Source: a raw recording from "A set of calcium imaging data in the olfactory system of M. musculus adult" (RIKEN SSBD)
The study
In vivo two-photon GCaMP imaging of sensory neurons, their axon terminals in glomeruli, and mitral/tufted cells, comparing activity during nasal airflow and during odors at several dilutions.

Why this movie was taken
It is one trial of a concentration series (ethyl hexanoate at several dilutions, amyl acetate, and a no-odor blank) made to compare responses across odors and dilutions. Here the odor is ethyl hexanoate 1:900 (read from the file label) in a living, tracheotomized mouse with artificial sniffing, one cycle per 0.6 s (inferred). GCaMP3 (brighter when calcium rises) is thought to be in mitral/tufted cell dendrites in glomeruli (inferred). Both panels show the same 509 x 24 µm strip, 0.66 µm per pixel. Top: gray fluorescence. Bottom: dF/F against the mean of 48-53 s; black no change, red +30%, yellow +80%, white +150% or more, blue -25%, cyan -50%. 207 frames, 0.106 s apart (each the mean of 3 scans), cover 48.0-69.8 s of a 73 s recording. Odor onset was not recorded; about 55 s is inferred from other trials of the series, and the offset is unknown. Blurred; no motion or bleaching correction, so drift can mimic signal.

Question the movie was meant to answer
Does fluorescence in the strip change around odor delivery at this dilution, and if so where, when, in which direction, and in step with sniffing?

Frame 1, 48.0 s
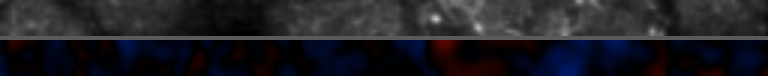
This strip probably crosses several glomeruli of the olfactory bulb, where axons of sensory neurons sharing one odorant receptor release glutamate onto the apical dendritic tufts of mitral and tufted cells. The mottled, moderately fluorescent domains fit tuft neuropil filled with GCaMP3. The dark gaps between them could be interglomerular space or vessels, and the few compact bright spots are perhaps strongly labelled dendrites or small cell bodies.

In other work, depolarized tufts admit calcium through voltage-gated channels and NMDA receptors, while periglomerular and short-axon cells restrain them, so an odor can raise calcium in some glomeruli and lower it in others. Because airflow alone can also drive sensory neurons, tuft calcium may follow the 0.6 s artificial sniff. The trial asks which glomeruli ethyl hexanoate at 1:900 recruits beyond that drive.

At present the tufts appear to be at rest, about 7 s before the inferred odor onset. Resting GCaMP3 outlines the neuropil, and dF/F shows only weak, patchy rises and dips, with no whole domain strongly active. This frame lies inside the baseline window, so values near zero are expected. The small deviations could be spontaneous or sniff-driven calcium, noise or slight tissue movement, and one frame cannot separate these.

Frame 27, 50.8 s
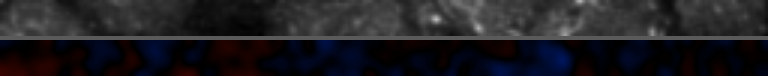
The glomerular tufts already follow the artificial sniff before any odor arrives. The clearest swing is in the domain next to the one holding the brightest branching processes. Its calcium rises at 48.2, 48.8, 49.4, 50.0 and 50.6 s, one rise per 0.6 s cycle, and falls below its mean in between. The 49.4 s rise is the largest of these, about +12% averaged over the domain and nearly +20% locally. The domain at the far end of the strip does the reverse, peaking near 49.1, 49.7, 50.3 and 50.9 s.

Each puff of air probably drives sensory axons mechanically, since airflow without odor is thought to entrain sensory neurons at least partly this way [PMC7378796]. Mitral and tufted cells can then synchronize within a glomerulus through gap junctions and glutamate spillover. The opposed far-end domain may receive its drive, or its inhibition, at another phase of the sniff. A small focus change with each puff could add to the signal. Any odor response must exceed this rhythm.

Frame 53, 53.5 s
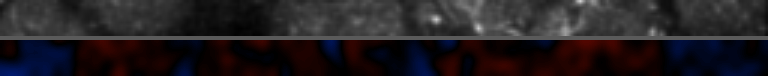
The tufts keep their weak sniff rhythm without odor, and no glomerulus enters a sustained active state. The domain beside the brightest processes rises near 51.2, 51.8, 52.3, 53.0 and 53.5 s to at most about +5% and dips to about -10% in between. Most other domains swing with it by a few percent. The far-end domain runs about half a cycle late, with its clearest rises at 52.0 and 52.7 s.

The pace matches the 0.6 s sniff, so airflow probably drives it. The opposition starts abruptly at the dark border of the far-end domain, and the domain just across that border swings with the rest. Separate glomerular inputs with different sniff phases explain a step like that better than tissue tilting, which should grade along the strip. In other work, mitral and tufted cells also lock to different moments of the sniff without odor [PMC7378796]. A small focus change with each puff is not excluded.

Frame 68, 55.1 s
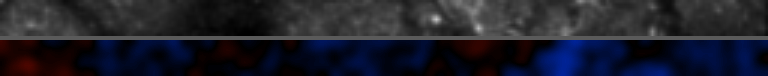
The tufts keep cycling around rest with each sniff, and no glomerulus has switched into a sustained response as the inferred odor onset arrives. The domain next to the brightest processes rises at 53.5, 54.1 and 54.8 s and falls at 53.8, 54.5 and 55.1 s. The last trough averages about -9%, as deep as the ones before it. The far-end domain peaks near 53.8, 54.4 and 55.0 s, again opposite.

These reversals within about 0.3 s keep a regular 0.6 s spacing and are slow enough for GCaMP3, whose fluorescence halved in about 0.2 s after short spike trains in cortical slices [PMC3465963]. Airflow-driven calcium is therefore a sufficient explanation, although processes also soften in the troughs, so a slight focus change may contribute. The 55.1 s dip is one more sniff trough and is not evidence of odor-evoked inhibition; that would require the domain to stay low across several sniffs.

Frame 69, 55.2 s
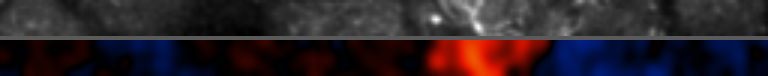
The tufts of one glomerulus-like domain, around the brightest processes, have abruptly raised their calcium at about the inferred odor onset. Within one 0.1 s frame, dF/F goes from near zero to about +35% along the brightest processes and +45% locally, spanning about 80 µm. This far exceeds any pre-odor swing. Both the bright processes and the dimmer neuropil beside them brighten, and the rise ends sharply at the neighbouring domain. Sensory axons carrying one receptor probably fired together and depolarized the shared mitral/tufted tufts, opening their calcium entry routes.

The processes also sharpen, so a focus shift may add to the signal, but the size and clear border favour calcium. The adjoining domain stays modestly below baseline, as it already was at 55.1 s in its sniff trough, so this is not new lateral inhibition.

One frame cannot distinguish odor drive from a strong airflow-evoked or spontaneous burst; recurrence at the next sniffs would favour odor.

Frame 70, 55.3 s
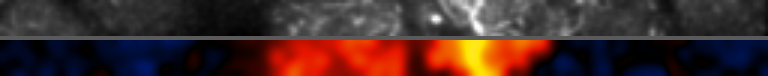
A second glomerulus has joined the response about 0.1 s after the first. Its tufts, across a narrow quiet gap from the brightest processes, go from near zero to about +30% on average, and up to +45% locally, over about 90 µm in one frame, while fine processes emerge throughout their neuropil. In the first glomerulus calcium is still climbing, reaching about +75-90% along the brightest processes and less on the flanks.

Two bounded domains rising while the rest stays near or slightly below baseline is hard to explain by focus shift alone, and favours receptor-specific sensory input. The staggered start could reflect different odor sensitivity: more sensitive sensory neurons may reach threshold earlier in the sniff. The lead shrinks to roughly half or less in the series trial at 1:100, which fits this view. Differences in local inhibition or GCaMP3 level could also contribute.

The neighbour beyond the first glomerulus is less negative than at 55.2 s, as its sniff swing predicts, so lateral inhibition is not evident. The timing fits the inferred odor onset, but later sniffs must still exclude a strong airflow-driven burst.

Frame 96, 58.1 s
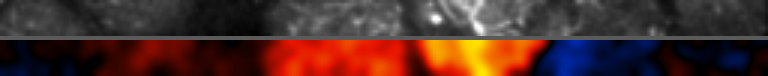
Both glomeruli are refilled by every sniff, which makes odor drive much more likely than one airflow burst. Tuft calcium peaks in both together at 55.9, 56.6, 57.1 and 57.7 s, one sniff apart, and does not clear fully in between. The first holds its peaks, at about +105-110% along its brightest processes. The second peaks at about +120% at 55.9 s and then weakens with each sniff, to +107%, +86% and +66%, reaching a +32% trough at 58.1 s.

Only one glomerulus fading argues against a common focus shift. Receptor adaptation or presynaptic inhibition of its sensory terminals could weaken each volley.

A third domain, beyond the wide dark gap, behaves differently. It loses its sniff swing and sits about 4% below baseline until 55.7 s, then rises with the sniffs to +8% at 56.6 s and +17% at 57.8 s. It is probably a glomerulus first restrained and then slowly recruited. In other work, sensory glutamate input shows both adapting and slowly facilitating patterns during one odor [PMC8059884].

The neighbour beyond the first glomerulus swings below baseline, averaging about -6%, so weak inhibition is possible.

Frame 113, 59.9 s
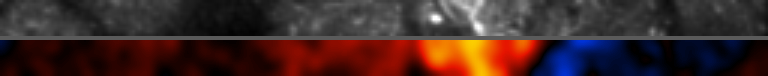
Both glomeruli keep riding the 0.6 s sniff, each volley arriving before tuft calcium fully clears. The pair peaks near 58.4, 59.0 and 59.5 s. Along the first glomerulus's brightest processes, the peaks hold at +99%, +97% and +95%, with troughs near +60-65%. In the second, the peaks fall from +51% to +40% and +33%, and it ends in a trough near +14%. The same odor and sniff therefore keep driving one glomerulus while its partner loses input, which suggests receptor adaptation or presynaptic inhibition specific to the second.

The third domain keeps its weaker sniff-paced response, with peaks of about +10-16%, larger than its pre-odor swings. The neighbour rises almost to baseline with each peak and falls to about -10% in between, while the far-end domain runs opposite, as both did before odor.

That opposed swing probably reflects airflow-driven calcium at different sniff phases, although a slight focus change is possible. The neighbour is not continuously suppressed, which keeps the case for lateral inhibition weak.

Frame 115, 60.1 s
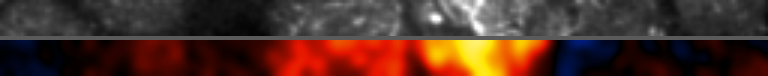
A new sniff-timed volley is probably recharging both glomeruli, so the odor-evoked drive persists even as the second glomerulus weakens. The first leads slightly: calcium along its brightest processes climbs from about +60% to +72% at 60.0 s and +85% at 60.1 s. The second stays near +15% at 60.0 s, then reaches about +27% across its width one frame later. The rise falls about 0.6 s after the 59.5 s peak.

The steepest rises of the two are only a few hundredths of a second apart, much less than the 0.1 s gap at response onset. The first glomerulus may receive more sensitive receptor axons that reach threshold earlier in each sniff, but a lag shorter than the sampling interval is weak proof.

The neighbour moves up from about -11% to -4% and the far-end domain dips slightly, the same opposed sniff swing as before odor. A focus change could add a few percent, too little for the rise in the second glomerulus.

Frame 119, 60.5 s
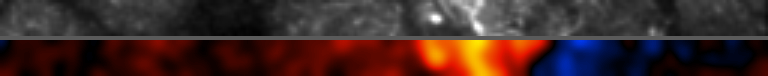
One sniff-timed pulse ends in both glomeruli, and the second returns close to rest while the first keeps most of its odor-evoked calcium. Both crest together at 60.2 s, about 0.6-0.7 s after the 59.5 s peak. The second then falls from about +33% to +11% by 60.5 s. Along the brightest processes of the first, calcium falls from about +87% to +60%.

Each volley still refills the second glomerulus, but from a nearly empty trough, while stronger input lets calcium remain high in the first.

The second halves in about 0.2 s and the first in about 0.35 s. In cortical slices GCaMP3 fluorescence halves in about 0.2 s after a short spike train [PMC3465963], so calcium clearing can explain these falls without tissue movement.

The neighbour sinks to about -12% and the far-end domain turns slightly positive, as in earlier sniff cycles. Their opposition is more likely a difference in airflow phase than inhibition caused by this pulse, though a slight focus change could contribute.

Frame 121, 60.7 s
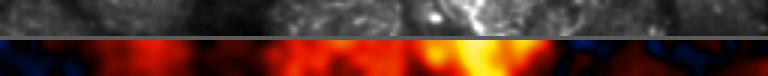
The next sniff-timed volley is probably recharging both glomeruli, about 0.6 s after the 60.1 s rise, so odor-evoked drive persists. Calcium along the brightest processes of the first climbs from about +60% to +90%, while the second goes from +11% to +19% at 60.6 s and +30% at 60.7 s across its width. Its tufts empty almost fully between sniffs but refill.

Both start rising by 60.6 s, so this cycle shows no clear lag and gives little support to a latency difference.

The third domain, beyond the wide dark gap, rises with them from about +8% to +18%, and to about +30% locally. This is several times its pre-odor swing of about 5%, and its peaks have been growing, so odor probably recruits these tufts gradually. Slowly strengthening sensory input or gradual release from inhibition could both do this.

The neighbour returns from about -12% to baseline and the far-end domain dips, the usual opposed sniff swing.

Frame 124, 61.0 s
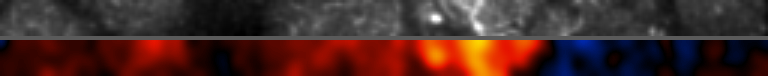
The sniff-timed pulse crests and ends in both glomeruli, repeating the previous cycle. Calcium peaks at about 60.7-60.8 s, 0.6 s after the last crest, then falls by 61.0 s: the second glomerulus from about +30% to +16%, the first from about +90% to +56% along its brightest processes. Peaks and troughs nearly match the previous cycle, so sensory drive has probably not yet collapsed. The compact bright body beside the first glomerulus stays elevated with it, at about +45-55%, perhaps a tufted-cell soma or thick dendrite sharing its input.

These falls fit tuft calcium clearing between volleys. The neighbour drops from slightly positive to about -7% and the far-end domain rises from near baseline to about +7%, keeping the opposed sniff phases seen before odor.

The third domain follows the same pulse, peaking at about +22% at 60.8 s and falling to +14%. It empties less completely than the second, so its calcium is building up from sniff to sniff.

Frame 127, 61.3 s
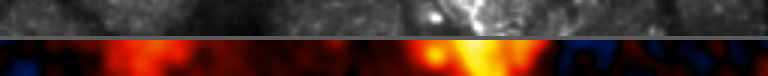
The third glomerulus responds more strongly just as the second fails to refill. In the domain beyond the wide dark gap, tuft calcium rises from about +13% at 61.1 s to +28% by 61.3 s, and to about +45% locally. This is its largest peak so far in a response that has grown over several sniffs. The first glomerulus recharges in step, from about +57% to +86% along its brightest processes, roughly 0.6 s after its last rise. The second only drifts down, from about +10% to +5%.

This split probably reflects separate receptor inputs. Drive to the second has failed or is late, while the third receives a stronger volley, perhaps odor-evoked or released from inhibition as the second falls silent. A common focus swing fits poorly, because the first and third rise while the second does not.

The trough at 61.1 s shows that the third is pulsed by the sniff, on top of calcium that no longer returns to baseline.

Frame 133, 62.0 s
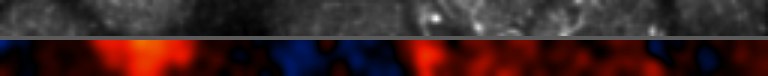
The first glomerulus has lost its odor-evoked drive: calcium along its brightest processes falls steadily from about +86% at 61.3 s to +45% at 61.7 s and +13% at 62.0 s. No volley refills it near 61.9 s, when the next was due, so its tufts are probably clearing calcium without new input. Halving takes about 0.2-0.3 s, plausible for GCaMP3. The neighbour's usual swing still occurs, from about -13% to +7%, which suggests that the sniff continued while the odor may not have. This peak is higher than during the response, so release from lateral inhibition may contribute.

The second glomerulus settles slightly below baseline, so its missing volley was a failure, not a delay. The third stays active, dipping to about +19% near 61.7 s and recovering to +29%. It may be disinhibited as the others fall silent, or receive airflow-driven input.

The compact body keeps more calcium than the tufts, probably because a soma or thick dendrite clears it more slowly. Beside it, in the narrow gap, a separate process stays near +25-30%, as if its own activity outlasts the first glomerulus.

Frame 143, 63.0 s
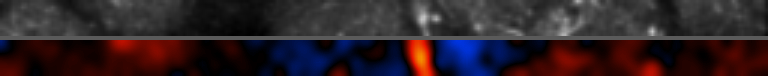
The third glomerulus is now losing its drive about a second after the first. Its tufts fall from about +29% to +16% by 62.3 s, refill to +25% at 62.5 s, one sniff later, then drop to +9% by 63.0 s. This late offset suggests odor-related input that built up slowly and ended late, or a rebound as other glomeruli fell silent.

The first glomerulus, now without refilling, sinks to about -8%, and to -20% in places, perhaps through after-inhibition or calcium falling below its airflow-driven resting level. The neighbour reaches about +13% at 62.5-62.6 s, its strongest peak since before the odor, which fits release from a modest suppression. The far-end domain's opposed peaks grow to about +15%. The second stays near -5%.

In the gap beside the first glomerulus, the separate process climbs from about +26% to +39%, and to nearly +60% locally, while the compact body next to it dims in place. Neither structure moves, so this is probably prolonged calcium activity in one dendrite or juxtaglomerular cell.

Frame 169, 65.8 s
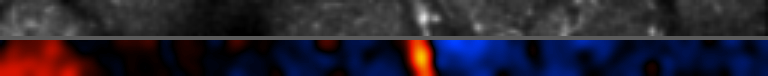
The odor response has ended in the first two glomeruli, while the third tapers off and one process beside the first stays strongly active. The third still rises once per sniff, to about +14% at 63.8 s, +10% at 64.3 s, +7% at 64.9 s and +5% at 65.6 s, so its volleys weaken gradually instead of stopping outright. The second stays near -5%, and the first near -11%, reaching about -20% in places.

The process in the gap climbs to about +50% at 64.8 s, and +75% locally, then begins to ease. GCaMP3 would have cleared calcium left from the odor, so this cell is probably still being driven or firing persistently. In other work, some glomeruli receive prolonged glutamate input that decays slowly after an odor [PMC8059884]. The compact body beside it keeps its place, which argues against a tissue shift.

The far-end domain peaks once per sniff, to about +15% on average and more than +25% locally at 65.8 s, opposite to the neighbour. Airflow-driven calcium probably produces this, and a small focus change may add to it.

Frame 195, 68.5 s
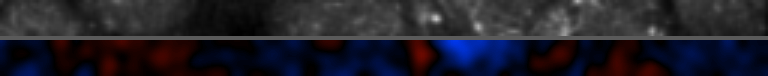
No glomerulus is driven again; the tufts remain in post-odor rest while the process beside the first glomerulus slowly returns toward baseline. Its calcium falls from about +44% at 66.2 s to +22% at 67.2 s and +8% at 68.5 s, and its outline fades in place as the compact body stands out again. A decline over about 2 s is much slower than GCaMP3 clearing, so activity in this process is probably winding down gradually.

The first glomerulus stays low throughout, at about -12% on average and more than -20% in places. It holds this level while the process beside it recovers, so one shift of tissue cannot explain both. Lingering inhibition, or loss of the resting airflow drive, could hold it low; bleaching may add a few percent, since the strip's other end has also drifted to about -5%.

The far-end domain peaks every 0.6 s, at 65.8, 66.4, 67.0 and 67.6 s, while the neighbour peaks in between. This opposed sniff rhythm continues without odor drive, as before the odor.

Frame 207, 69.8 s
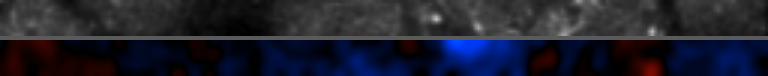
The strip ends without odor drive, and only the airflow rhythm remains. The far-end domain peaks near 68.7 and 69.4 s, the second time at about +12%. The neighbour peaks at 68.5, 69.1 and 69.7 s and falls in between. The opposed 0.6 s swing matches the pre-odor one in pace and phase, so it probably reflects airflow-driven calcium arriving at different sniff phases in different glomeruli, with perhaps a small focus change.

The process beside the first glomerulus is back at baseline by 69.2 s, while that glomerulus stays about 12% low, and more than 20% low in places. Lingering inhibition or reduced airflow drive remains possible; bleaching probably explains only part.

Across the trial, ethyl hexanoate probably raised tuft calcium in three glomeruli, each refilled by the sniff: one sustained, one adapting and one slowly recruited. It probably also drove one process that outlasted them. Odor-evoked inhibition remains unproven, and no washout or repeat at this dilution tests it.

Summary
In each olfactory bulb glomerulus, axons of sensory neurons sharing one odorant receptor excite mitral and tufted cell tufts, whose calcium GCaMP3 probably reports here. From the start the tufts followed the 0.6 s artificial sniff by a few percent, and the far-end domain ran opposite to the others. At 55.2 s calcium rose abruptly in one glomerulus, and about 0.1 s later in a second. Every sniff then refilled both. The first held its peaks near +85-110% along its brightest processes until 61.3 s, then collapsed by 62.0 s. The second peaked near +120% at 55.9 s, weakened sniff by sniff to +30% at 60.7 s, and was silent by 61.5 s. A third dipped by about 4%, rose with the sniffs from 56.6 s, peaked near +29% at 61.4-62.0 s, and faded by about 65.5 s. A process beside the first glomerulus kept rising to about +50% at 64.8 s and recovered by 69.2 s. The first glomerulus ended about 12% below baseline. The opposed airflow rhythm continued throughout.

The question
Yes. Fluorescence rises in bounded domains around the inferred odor onset: the first glomerulus at 55.2 s, the second at 55.3 s and the third from 56.6 s. The blank trial shows none of these rises, so odor drive is well supported. Delivery was not recorded, but the first glomerulus also falls from about 61.3 s at 1:8100, which suggests that odor lasted about 6 s. Sniff pacing is clear in every cycle, before, during and after odor. Tissue tilt is a poor main cause: sideways movement at the sniff rate was below 0.1 µm, the phase reverses abruptly at a glomerular border, and at 1:100 the first glomerulus shifts phase after odor while its neighbours do not. Small focus changes are not excluded. Decreases are modest. The first glomerulus falls about 12% below baseline here and at 1:8100 but not in the blank, where bleaching would also act. The neighbour's dip during odor, about -6%, is only suggestive.

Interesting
1. The third glomerulus is briefly restrained, then recruited slowly, and peaks as the others fail. In the series its rise comes later at 1:100 than at 1:900, and earlier at 1:8100. It could be inhibited by the others and rebound, or receive slowly facilitating input. I am confident of the timing, unsure of the cause. Presynaptic imaging and local GABA receptor block would separate these.

2. The second glomerulus fades while the first holds. At 1:100 it is silent within about 2 s, and at 1:8100 it barely responds. Simple loss of sensitivity therefore fits poorly; stronger adaptation or presynaptic inhibition at higher concentration fits better, as reported for glutamate input in other work [PMC8059884]. Repeat trials and GABA-B block would test this.

3. One process beside the first glomerulus stays active for seconds after the glomerulus has emptied. It appears in the same place at 1:100 and with amyl acetate, but not at 1:8100 or in the blank, so it is probably a dose-dependent afterdischarge, not displaced tissue. Its cell type is unknown. Tracing the process to its soma and recording from it would show whether it is a tufted or juxtaglomerular cell.

